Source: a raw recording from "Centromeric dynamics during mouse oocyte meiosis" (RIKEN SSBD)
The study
A collection of confocal time-lapses of mouse oocytes in meiosis, made to follow SUMO, PIAS ligases, Sgo2 and PP2A at centromeres, and centromeric cohesion.

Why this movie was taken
It is one of several recordings of oocytes expressing tagged SUMO1, SUMO2 or SUMO3; here SUMO3 in its conjugatable (gg) form, according to the folder name. No treatment is stated. Left panel: fluorescence, a maximum projection of 10 planes 2.7 µm apart. Green is tagged SUMO3 ("NG" in the file name is probably mNeonGreen); magenta is not named for this set and is probably H2B-mCherry, marking chromosomes. Right panel: transmitted light, middle plane only. Scale 0.085 µm per pixel, field 30 µm; 61 frames about 10 min apart, 0 to 599.7 min. The stage at time 0 is not recorded. 29 frames are missing and black, so short events may be lost. Whole-field jumps are probably microscope re-centring. Images are smoothed, gamma 0.8, with one fixed contrast per channel for this movie, so a weak channel can show mostly background; bleaching is uncorrected. Projection hides depth.
Question the movie was meant to answer (inferred from the record): where is tagged SUMO3 in the oocyte relative to the chromosomes, and does its distribution or level change over time during meiosis?

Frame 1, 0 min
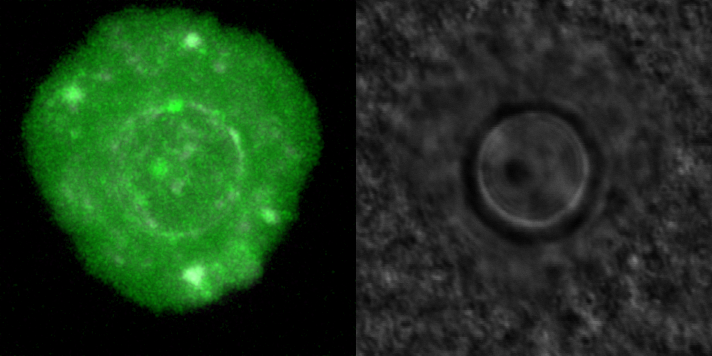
The oocyte is still in prophase I, with its germinal vesicle (GV) intact. At this scale the roughly 25 µm fluorescent body is the nucleus, not the whole cell, and the dark surroundings are cytoplasm. Tagged SUMO3 is therefore strongly nuclear, as expected where much of the SUMO machinery resides, although the signal cannot separate free SUMO3 from conjugates. The smooth 9–10 µm sphere in transmitted light is the nucleolus-like body. A thin ring where SUMO3 and the probable H2B signal overlap encircles it, suggesting condensed perinucleolar chromatin, the surrounded-nucleolus state typical of fully grown oocytes. Larger clumps with both signals near the nuclear edge are probably heterochromatin. SUMO3 also forms a focus on the ring with little chromatin signal, and another that aligns with a dark spot in the nucleolus, perhaps a cavity, though the projection could misplace it.

Normally, CDK1 activation breaks down the GV, chromosomes condense and attach to a spindle, and homologues separate at anaphase I while centromeric cohesion, protected by Sgo2–PP2A, holds sister chromatids together. SUMO ligases such as PIAS attach SUMO to chromosomal proteins. The movie asks whether SUMO3 stays with chromosomes, and where, once the nucleus opens. The slightly lobed GV outline might precede breakdown, but one frame cannot show that.

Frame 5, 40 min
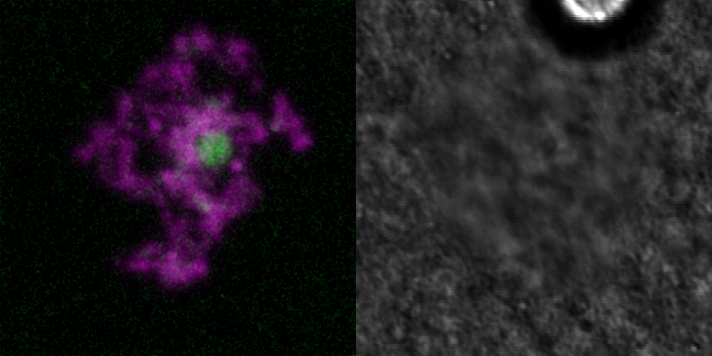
The oocyte has resumed meiosis: germinal vesicle breakdown (GVBD) falls within the unrecorded gap between 10 and 40 min. At 10 min the nucleus still held its SUMO3 and its nucleolus; now the nuclear SUMO3 pool has gone, transmitted light shows no nucleolus-like body, and the chromatin has condensed into tangled threads spread over about 22 µm, as in early prometaphase I. CDK1 probably drove this by disassembling the lamina and nuclear pores and dissolving the nucleolus.

Most SUMO3 probably escaped into the cytoplasm, which was almost black before and now gives a weak signal. A 25 µm nucleus emptying into a roughly 75 µm oocyte dilutes its contents more than twentyfold, so the loss need not mean deconjugation or degradation. What remains is a rounded body about 3 µm wide, partly enclosed by chromatin, and a thin, uneven coat of SUMO3 over most of the chromatin, strongest beside that body. This retained fraction is probably conjugated to or bound by chromatin, since free SUMO3 should have diffused away. The body may derive from one of the earlier SUMO3 foci, possibly the intranucleolar one, but the gap prevents tracing it. The refractile sphere at the edge is probably an oil or lipid droplet, not the nucleolus.

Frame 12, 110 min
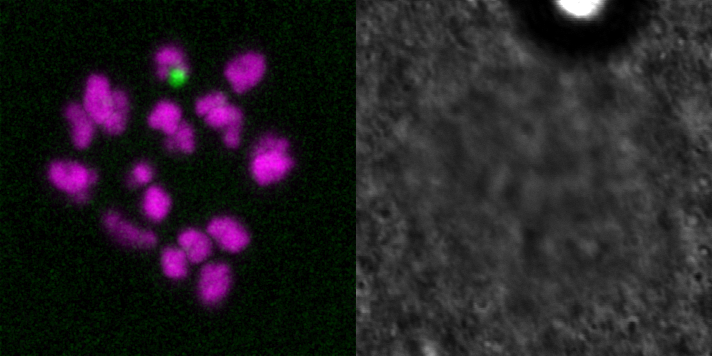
The oocyte has gone from tangled prometaphase threads to individual, compact bivalents. Threads were already thickening and separating at 50 min; by 110 min most chromatin bodies are smooth, about 2–4 µm across and brighter, as expected when condensin packs the same DNA more tightly. About fifteen can be counted against an expected 20, probably because some overlap in projection. They still span about 22 µm with no plate, so congression has not finished. Many lie toward the outside of the group, perhaps pushed there by a growing microtubule mass, but the spindle is unlabelled.

The SUMO3 body shrank slightly by 50 min and is now a brighter focus about 1.3–1.6 µm wide beside one peripheral bivalent. If it is the same body, its contents have probably concentrated; the hour-long gap leaves a new focus possible. Meanwhile chromatin is losing SUMO3: the coat that still covered most threads at 50 min has faded to a trace, with small, much weaker spots left on about five bivalents. These spots could be pericentromeric heterochromatin or remnants of SUMO3-rich nuclear material. They mark only a minority of bivalents, so no general centromeric pattern is detectable yet.

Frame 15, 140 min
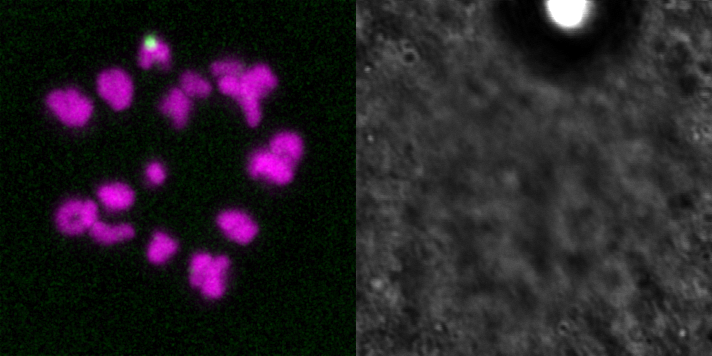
The bivalents are rearranging around a largely cleared centre while remaining in prometaphase I. At 110 min several lay inside the group; by 140 min most form an open, irregular ring of unchanged span, about 22 µm, with one small body left in the middle. In other mouse oocytes, bivalents gather as a belt around the growing spindle before biorienting (PMC12457643). This could be that stage, with microtubules displacing them outward, though the spindle is unlabelled and projection hides depth. One bivalent now has a central hole, consistent with a ring bivalent joined by crossovers on both sides of the centromeres.

The SUMO3 focus lay dimmer and clear of chromatin between two bivalents at 120 min, then overlapped the outer tip of a peripheral bivalent at 140 min. If it is the same focus, its association with chromatin is loose or changing, which favours a separate SUMO3-rich body over a fixed chromosomal site. A few much weaker SUMO3 spots persist on other bivalents, so some chromosomal sites have not yet lost their SUMO3, but most bivalents carry none and no general centromeric pattern is detectable.

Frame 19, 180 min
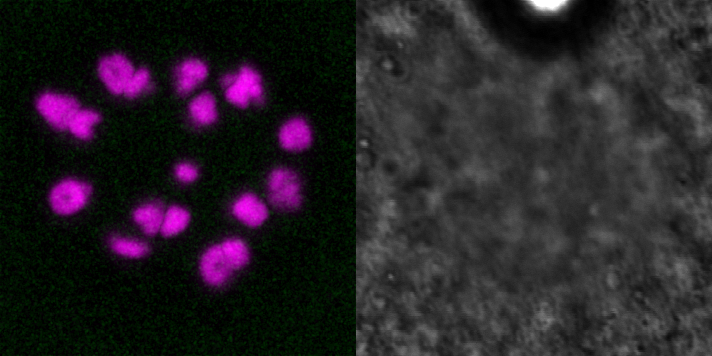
The bivalents hold their prometaphase I belt rather than gathering into a plate. They still form an open ring about 20–23 µm across with one small body near the middle, and several neighbours that overlapped at 140 min are now separate. Such a lasting ring fits a prometaphase belt seen roughly end-on, around a microtubule mass that keeps the centre clear. In transmitted light the enclosed cytoplasm is smoother than the granular surroundings, as if organelles were excluded, but the spindle remains unlabelled.

The SUMO3 focus changes more. At 150 min it lay just outside the outer tip of its bivalent, clear of the chromatin; by 180 min it is gone. This strengthens the idea of a loosely associated body rather than a chromosomal site. It may have dissolved or been deconjugated, or drifted out of the imaged volume; the unrecorded half hour cannot separate these. The weak SUMO3 spots on other bivalents have faded over the same period, leaving at most one marginal spot. That parallel loss makes dissolution or deconjugation more likely than drift alone. No centromeric pattern is distinguishable, although a weak pool could lie below detection.

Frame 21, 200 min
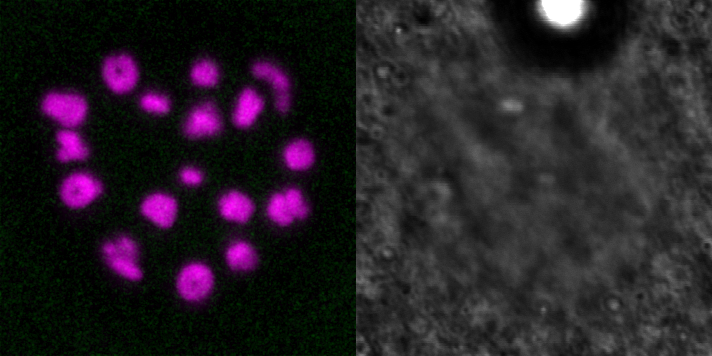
The bivalents are still spacing themselves out in prometaphase I rather than forming a plate. The belt stays about 21–22 µm across, with several bodies now lying inside it and the small one near its centre. Neighbours that overlapped at 180 min have parted, one pair from about 2 to 4 µm. About 17 bodies can now be separated, nearer the expected 20. This looks like mutual spacing of whole bivalents, not anaphase: the partings are local, in different directions, and no two sets move toward poles. Microtubule-based pushing and unstable kinetochore attachments could drive it.

Several bivalents show a dark centre, which fits ring bivalents or a view down their long axis. One, about 5 µm long, is bent, perhaps a rod bivalent lying more in the image plane. In transmitted light, the smooth central zone has faint oblique streaks, possibly spindle fibres, though these would complicate a strictly end-on view.

The SUMO3 focus has not returned, and no centromeric signal rises above background.

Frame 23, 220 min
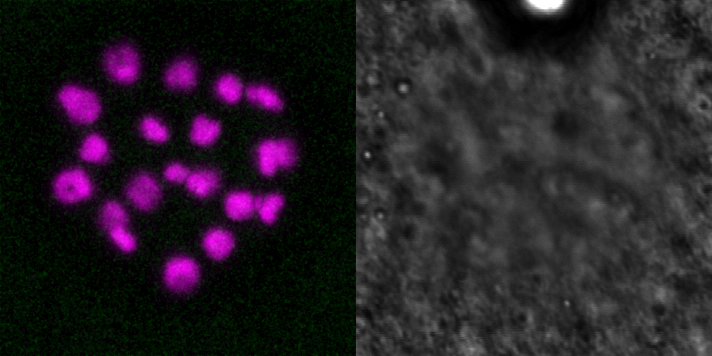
The bivalents are now closing in on the belt's empty centre, still in prometaphase I and without a clear plate. Relative to their neighbours, two on one flank have moved about 2–3 µm inward. The small central body now touches a larger one, and four others lie nearer the middle. The group has narrowed from about 23 to 21 µm in one direction but not in the other. This could be early congression, with kinetochore attachments and motors drawing bivalents toward the spindle equator. A plate seen end-on would also look like a filled disc, and tilt or movement in depth could bring bodies together in projection.

Some 18–20 bodies can be told apart, consistent with 20 bivalents and no homologue separation. The long bent bivalent seems to have become shorter and straighter, perhaps by rotating, though its identity is uncertain across 20 min.

SUMO3 remains undetectable on chromatin, centromeres included.

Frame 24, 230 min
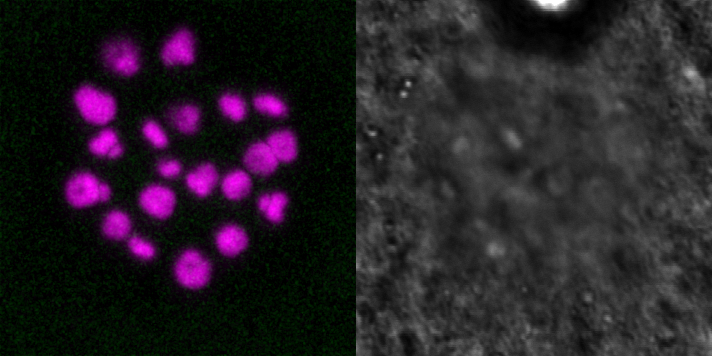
The bivalents are still being shuffled in prometaphase I, not drawn steadily inward. One central bivalent closed in by nearly 2 µm, separating from its peripheral neighbour, while another at the rim moved about 2 µm outward. The group narrowed slightly in one direction but lengthened to about 22 µm in the other, so the 220 min suggestion of early congression is not supported as a group-wide trend. Bidirectional movements fit unstable kinetochore attachments being made and corrected, though the microtubules are unlabelled.

About 20 main bodies now separate, matching 20 intact bivalents; small side lobes on two are probably chromosome ends exposed by rotation. One inner bivalent brightened and another dimmed, more likely through movement in depth between widely spaced planes than altered condensation. Several refractile spots in the smooth central zone coincide with inner and outer bivalents, suggesting these lie near the middle plane, as a flattened disc seen face-on would allow.

SUMO3 remains undetectable on chromatin.

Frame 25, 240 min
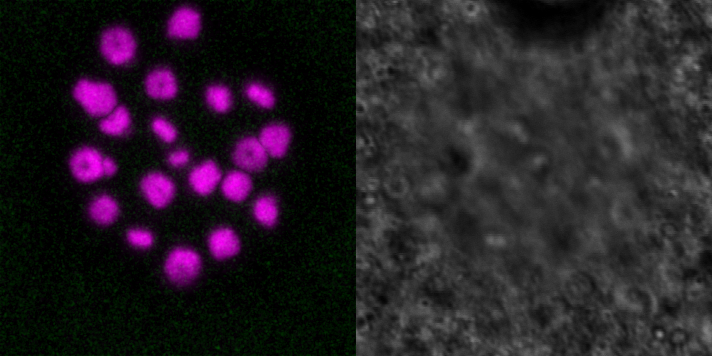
The bivalents keep being repositioned one by one in prometaphase I, without homologue separation or progress toward an obvious plate. After allowing for a shared drift, one inner bivalent travelled nearly 3 µm outward, closing on a rim neighbour from about 7.5 to 5 µm. Meanwhile the central group kept its arrangement. Such a selective move is what a changed kinetochore attachment or motor-driven sliding would produce, although the microtubules are unlabelled. The group lengthened again, to nearly 24 µm, and narrowed slightly across, so it may be reshaping with the spindle, or tilting.

The travelling bivalent was dim at 230 min and is now brighter and disc-like with a dark centre, and a dim rim bivalent has changed similarly. This supports movement in depth or rotation over altered condensation. Several such discs could be bivalents viewed along the line joining their homologues, as an end-on spindle would give, but ring bivalents could look alike.

Twenty bodies remain, and SUMO3 is still undetectable on them.

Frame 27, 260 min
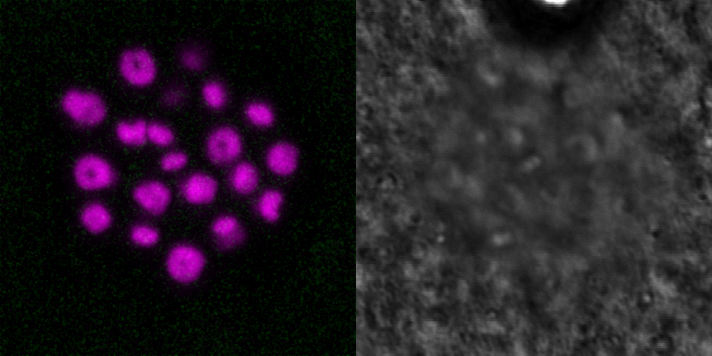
The oocyte stays in prometaphase I, with its bivalents still being repositioned individually and its belt rounding up. The two bivalents at the belt's elongated end moved inward, mostly after 250 min, shortening it from about 23.5 to 20.5 µm, while the rest kept its size. The lengthening at 240 min was therefore temporary, not spindle elongation toward anaphase. One of these bivalents and the traveller noted at 240 min are now very faint. Condensation should not fall so fast at two neighbours, so they have probably moved toward the edge of the imaged depth, making this end of the belt tilt or fold; the altered focus of the nearby droplet suggests that a shift of the cell or focus may contribute.

Elsewhere, an overlapping pair parted from about 2.3 to 5 µm while two other bivalents closed from about 4 to 2.4 µm. Such opposite, stepwise moves fit attachments still being corrected. With the faint ones, twenty bodies remain, so homologues have not visibly separated. SUMO3 shows no centromeric or chromosomal pattern.

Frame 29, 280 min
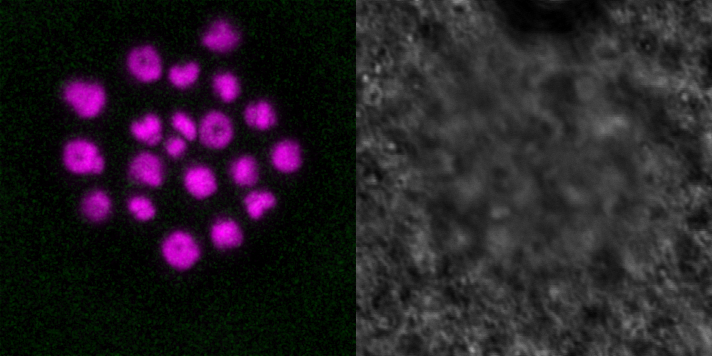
The oocyte remains in prometaphase I, with its bivalents still changing neighbours and no metaphase plate. The two faint bivalents have regained their signal, supporting movement in depth or a focus shift over decondensation. One moved outward by about 2.5 µm relative to the group, returning the belt to about 22 µm long, so the rounding described at 260 min was temporary and perhaps partly tilt.

Inside the belt, one of two touching bivalents slid away from its partner toward a ring-shaped bivalent, closing that spacing from about 5.4 to 2.6 µm. Two on the opposite flank moved about 1.5 µm inward. These mixed directions fit continuing attachment correction or motor-driven sliding, with microtubules unlabelled. Several bivalents now look notched or two-lobed, probably because rotation exposes their arms or paired homologues; with twenty bodies still countable, this is not evidence of separation.

SUMO3 remains undetectable on chromatin, including any centromeric pattern.

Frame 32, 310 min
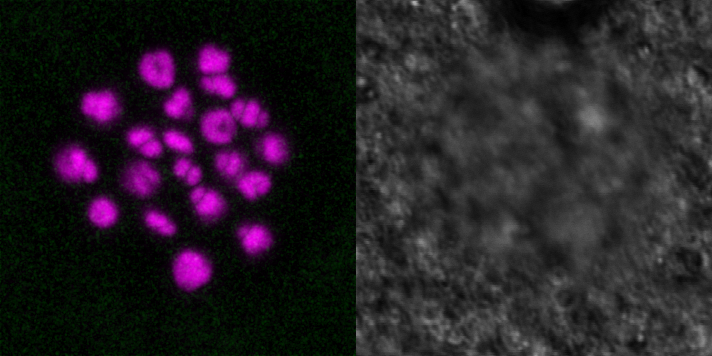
The bivalents may be starting to share an orientation, though the oocyte still shows no clear plate or homologue separation. More of them now look two-lobed, with lobe centres about 1–1.3 µm apart, and in several, including three inner ones, the lobes line up along a similar diagonal. Random rotation, my 280 min explanation, would not readily give this. Bioriented homologues pulled along a tilted spindle axis could, and so could a shift of the cell while the widely spaced planes were collected. Round and ring-shaped bivalents persist, so any alignment is incomplete.

Positions are still being adjusted. Two neighbours at the belt's elongated end closed from about 4.3 to 2.2 µm, while two at the opposite end parted from about 4 to 6 µm. The group remains roughly 20–21 µm across, with twenty bodies countable, so the lobes are best read as parts of intact bivalents.

SUMO3 remains undetectable on chromatin, including at centromeres.

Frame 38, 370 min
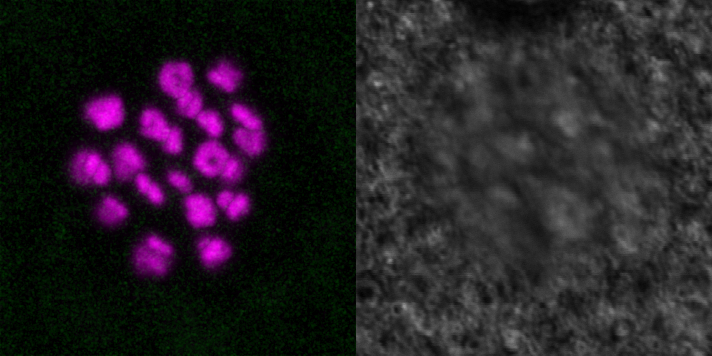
The bivalents drew closer together in prometaphase I, the best sign of congression so far. The group held its size until 340 min, then contracted by 370 min, mainly along the diagonal shared by many bivalent lobes. There, the distance between the outermost bivalent centres fell from about 17 to 15 µm, against less than 1 µm across it. Kinetochores and motors drawing bivalents toward the equator of a tilted spindle could explain this, though tilting could also shorten the projection.

The shared diagonal persisted throughout in several elongated or two-lobed bivalents, making the shift during plane collection raised at 310 min less likely and partial biorientation more plausible. Others remain round or ring-shaped, and the group's outline is nearly circular, so a foreshortened plate is not evident.

One bivalent left its rim partner and moved inward, their spacing growing from about 2.2 to 4 µm. Twenty bodies still fit unseparated homologues, and SUMO3 remains undetectable on them, centromeres included.

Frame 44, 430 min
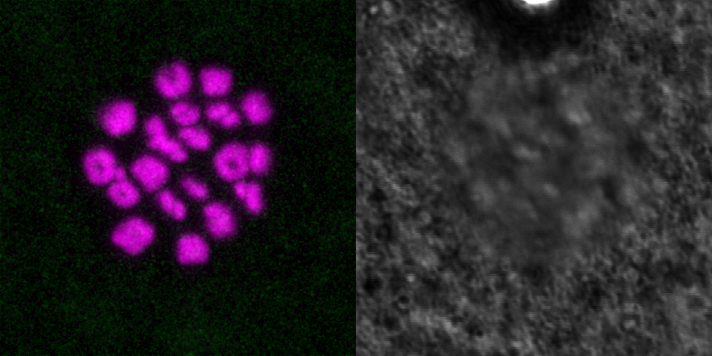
The bivalents continue to gather along one axis, compatible with congression in late prometaphase I. Along the diagonal shared by many bivalent lobes, the distance between the outermost centres fell from about 15 to 14.3 µm by 390 min and 12.6 µm by 430 min, while across it stayed near 15 µm. This one-directional narrowing could be kinetochore-driven movement toward the equator of a steeply tilted spindle. Tilting alone could also do it, and the droplet's changing focus suggests that the cell or focal plane moved. Faint streaks in the transmitted-light central zone at 390 min seem to run along the same diagonal, possibly spindle fibres.

Local adjustment continues: one rim bivalent closed on a ring-shaped neighbour from about 4 to 3 µm, while a touching pair parted from about 2 to 3 µm. Bivalents dim at 370 min recovered, again favouring a depth effect. Twenty remain, with no homologue separation.

SUMO3 is redistributing weakly: the cytoplasmic signal is rising, while the zone around the bivalents is now darker than the cytoplasm farther out, as if the spindle region excluded it. All the bivalents average slightly more SUMO3 than this depleted zone, though not more than the cytoplasm, so chromatin may be starting to retain it. No foci or centromeric pattern is visible.

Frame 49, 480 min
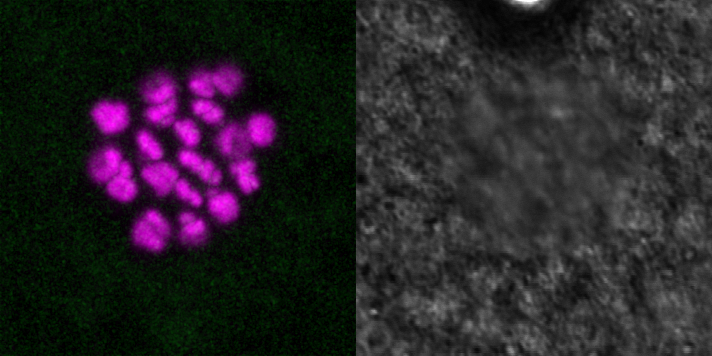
SUMO3 is returning to the chromosomes as the bivalents draw into a more compact group, but the oocyte still shows no homologue separation 7–8 h after GVBD. The SUMO3 signal on bivalents drew level with the cytoplasm by 460 min. By 480 min it is about 1.2 times the cytoplasmic level and 1.8 times that of the depleted spindle-like zone around them, with small brighter spots on a few. The chromatin marker hardly changed, so crosstalk or tighter packing is unlikely. In elongated bivalents the signal runs along the whole length rather than sitting only at the ends, which suggests broad chromosomal binding or conjugation, not an exclusively centromeric mark.

Narrowing along the shared lobe diagonal has almost stopped (about 12.6 to 12.1 µm), whereas the width across it fell gradually from about 15 to 13.5 µm. Much of the rim also shifted in the same turning sense by 460 min, so rotation or tilting of the spindle, which is unlabelled, may contribute.

Biorientation has better support: at least five inner bivalents now lie elongated or two-lobed and roughly parallel, as if homologues were being pulled along a common axis, though many rim bivalents remain round. Neighbours still change: one rim pair closed from about 4 to 2 µm, while a central pair parted from about 2.2 to 3.6 µm. A ring-shaped bivalent became faint, probably through movement in depth. Some twenty bodies remain.

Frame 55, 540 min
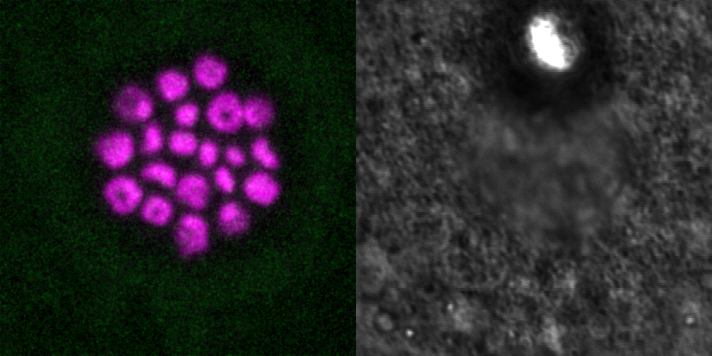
The bivalents now look like a metaphase I plate seen nearly face-on, and all of them have become clearly marked with SUMO3. Its signal on chromosomes has about doubled its excess over the surrounding zone since 480 min, while the chromatin marker barely changed. Each of the 20 bodies is about 1.4–2.3 times brighter in SUMO3 than the zone between and around them, which stays darker than the cytoplasm beyond, as if the spindle excluded free SUMO3. This probably reflects renewed conjugation to, or binding at, chromosomal proteins, although a rising cytoplasmic pool may feed it. SUMO3 is more concentrated toward the middle of each body than the chromatin is. Seen face-on, that could mean stacked centromeres or chromosome axes, but no centromere is labelled.

Through 510 min many bivalents still overlapped and inner ones remained two-lobed along the shared diagonal. By 540 min most are round or compact, three have dark centres, and the diagonal pattern is largely lost. Spindle tilting toward the viewing axis would explain these changes together, with homologues stacked in depth; the droplet's roughly 4 µm approach to the group is compatible with the cell rolling or the spindle moving.

Several touching pairs parted from about 2 to 3 µm while the group kept its 13–14 µm long dimension, so this is spacing within a plate rather than spreading. Larger bivalents lie mainly at the rim and smaller ones inside, perhaps sorted by size. The faint bivalent of 480 min is now a bright ring, again favouring movement in depth. In this view, twenty bodies cannot exclude early homologue separation along depth.

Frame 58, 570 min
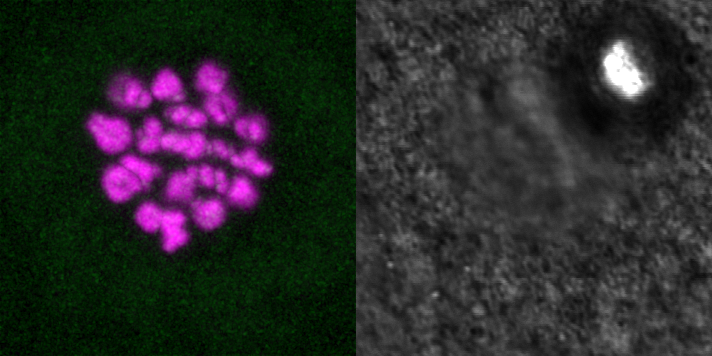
The homologues have become partly distinguishable as offset lobes, either because the face-on metaphase I plate has tilted or because early anaphase I has begun. At 550 min the same 20 bodies were still distinct. By 570 min many bivalents have become paired or notched, with lobe centres roughly 1.5–2 µm apart, often along a similar shallow oblique direction, and overlaps make a count of 20 impossible.

A tilt would expose homologues that had been stacked in depth, and the droplet's roughly 7 µm movement relative to the chromosomes suggests that the spindle or cell did move. Anaphase I is also plausible about 9 h after GVBD, since separase opening the arms while Sgo2–PP2A spares centromeric cohesion would give two offset sets. The group keeps its roughly 15 µm width without a cleared midzone, so separation is not established. Faint streaks in the central zone run more steeply than the lobe direction and do not settle the spindle axis.

SUMO3 stays on the chromosomes and has strengthened slightly: their signal is about 1.7 times that of the cytoplasm and twice that of the zone next to them. It follows both lobes of many bivalents rather than one point on each, so it looks like a broad chromosomal coat with brighter patches. The zone around the chromosomes, still clearly depleted at 550 min, has partly refilled, either because the spindle tilted or because free SUMO3 is rising.

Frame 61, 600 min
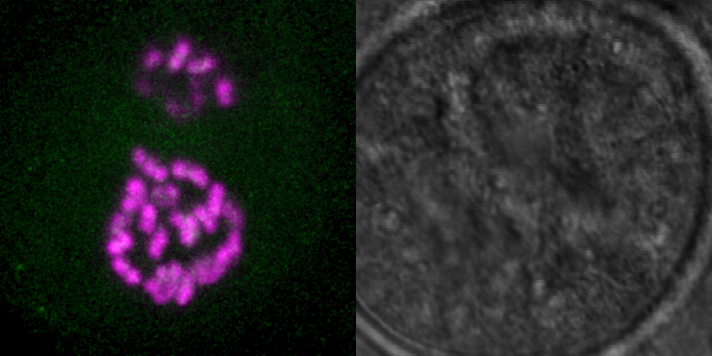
The oocyte has probably passed through anaphase I: its chromosomes now form two groups, their centres about 13 µm apart in projection, with a chromatin-free gap of about 3 µm, where at 570 min they formed one. This makes early anaphase the more likely reading of the offset lobes at 570 min, though the split itself was unrecorded. Separase probably cut arm cohesion to free homologues, and spindle elongation drew them apart. The larger group is a loose ring of roughly twenty slender, partly two-lobed bodies, as expected of sister pairs still joined at Sgo2–PP2A-protected centromeres. The smaller group, nearer the cell edge and perhaps bound for the polar body, has four or five bright bodies and several faint ones. Some probably lie outside the imaged depth, so unequal segregation cannot be judged.

The transmitted-light outline, about 30 µm wide, is too small for the whole oocyte, whereas the chromosome group is of ordinary size. The middle plane therefore probably cuts a cap of the cell, or an emerging polar body, which fits a spindle pointing partly along depth. No cleavage is clear.

SUMO3 is carried on the separating chromosomes of both groups, about 1.7 times as bright as the nearby cytoplasm on the larger one, with uneven bright patches that cannot be assigned to centromeres. A faint diffuse SUMO3 haze in the gap is about 1.4 times the signal beside the larger group. In worm oocytes SUMO gathers between chromosomes in early anaphase I (PMC6679583), but here the haze could also be thicker or out-of-focus material.

